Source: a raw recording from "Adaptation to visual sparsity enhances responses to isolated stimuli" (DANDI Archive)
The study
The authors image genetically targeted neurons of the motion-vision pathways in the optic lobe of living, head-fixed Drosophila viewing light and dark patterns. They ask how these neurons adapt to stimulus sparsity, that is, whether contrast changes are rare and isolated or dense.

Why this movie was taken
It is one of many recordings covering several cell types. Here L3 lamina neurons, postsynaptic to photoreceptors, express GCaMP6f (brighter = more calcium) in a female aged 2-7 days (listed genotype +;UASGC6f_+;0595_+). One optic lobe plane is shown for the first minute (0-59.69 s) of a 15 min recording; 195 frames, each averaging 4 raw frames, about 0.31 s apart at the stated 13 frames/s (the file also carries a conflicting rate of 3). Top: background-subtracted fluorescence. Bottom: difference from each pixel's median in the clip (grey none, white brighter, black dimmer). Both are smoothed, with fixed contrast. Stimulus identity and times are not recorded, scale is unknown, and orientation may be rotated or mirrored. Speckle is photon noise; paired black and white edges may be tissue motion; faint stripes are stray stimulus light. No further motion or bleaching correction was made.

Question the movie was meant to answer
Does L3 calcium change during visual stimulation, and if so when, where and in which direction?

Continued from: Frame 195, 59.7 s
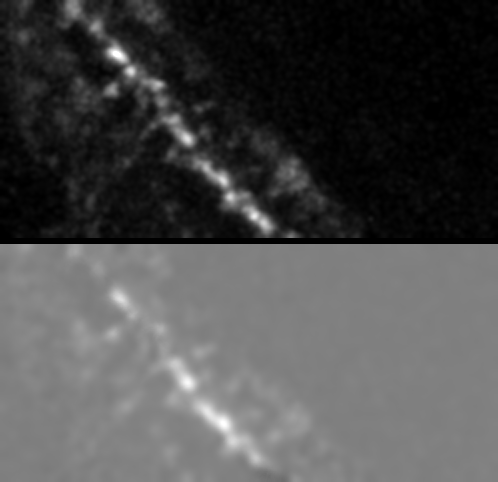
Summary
L3 neurons carry luminance and contrast signals to the medulla. From other work, light makes photoreceptors release histamine, which opens Ort chloride channels and inhibits L3; dimming lifts this inhibition and lets calcium enter the terminals. The beaded row is most likely these terminals in layer M3, roughly ordered by column.

GCaMP6f stayed high until 4.0 s, then rose and fell along the row about every 2.1 s, peaking near 5.5, 7.7, 9.8, 12.0, 14.2, 16.0 and 18.2 s. The last peak relaxed to a plateau until 21.8 s, and the row sank below its clip median. Four travelling waves broke the low period: from the far end toward the brighter parallel patch at 27.4-28.0 s, the other way at 40.3-41.2 and 46.8-47.7 s, and again from the far end at 57.2-57.8 s. From 58.5 s a plateau like that of 19-21.8 s returned. Changing histamine inhibition probably drives this, but the movie shows only calcium.

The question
Yes, with limits. L3 calcium changes in both directions, centred on the terminal row and fine processes beside it. Stray stimulus light in the unlabelled field gives indirect timing: it is weak during the plateaus and the rhythmic peaks and strong during the lows, so calcium rises when the field dims and falls when it brightens. It stays on during the travelling waves, which therefore need a local cause. A second L3 recording, from another fly and also its first minute, shows the same sequence about 0.6 s earlier, so the changes almost certainly follow the stimulus protocol.

The movie cannot show the pattern on the screen or say what moved during each wave. "Below median" is relative to this minute, mostly its lit periods, not to rest. The equal plateaus at 20 and 59 s make bleaching a minor factor, and movement affects only local amplitudes. Adaptation to sparsity cannot be judged.

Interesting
1. Calcium waves cross the row in about 0.4 s (27.4, 40.3 s) or 0.8-0.9 s (46.8, 57.2 s) and reverse direction, whereas the rhythmic rises start everywhere within 0.1 s. They could map moving dark edges; I am confident of the order, fairly confident of the cause. Columns about to be reached often dip first (far end at 40.3, 47.1, 56.6 s), which could be lateral inhibition or a bright flank; confidence is moderate. The stimulus log and a single bar moved at known speeds would test both.

2. Diffuse tissue beside the row usually rises slightly before its neighbouring terminals, whichever way the wave travels, and fades sooner in prolonged dark (19.4, 58.8 s). It may be another labelled cell type with a faster, more transient response. Confidence is low to moderate, since timing is near the frame interval. Co-labelling L3 and an L3-specific split-GAL4 would test this.

3. Persistence in the dark differs between columns in a repeatable way: in the 18-21.8 s plateau the far end keeps about a fifth of its peak and the middle about two-thirds, and the opening plateau shows a weaker gradient of the same kind. This could be intrinsic to the columns or reflect which columns view the screen. Confidence is moderate. Uniform full-field steps covering every receptive field would separate these.

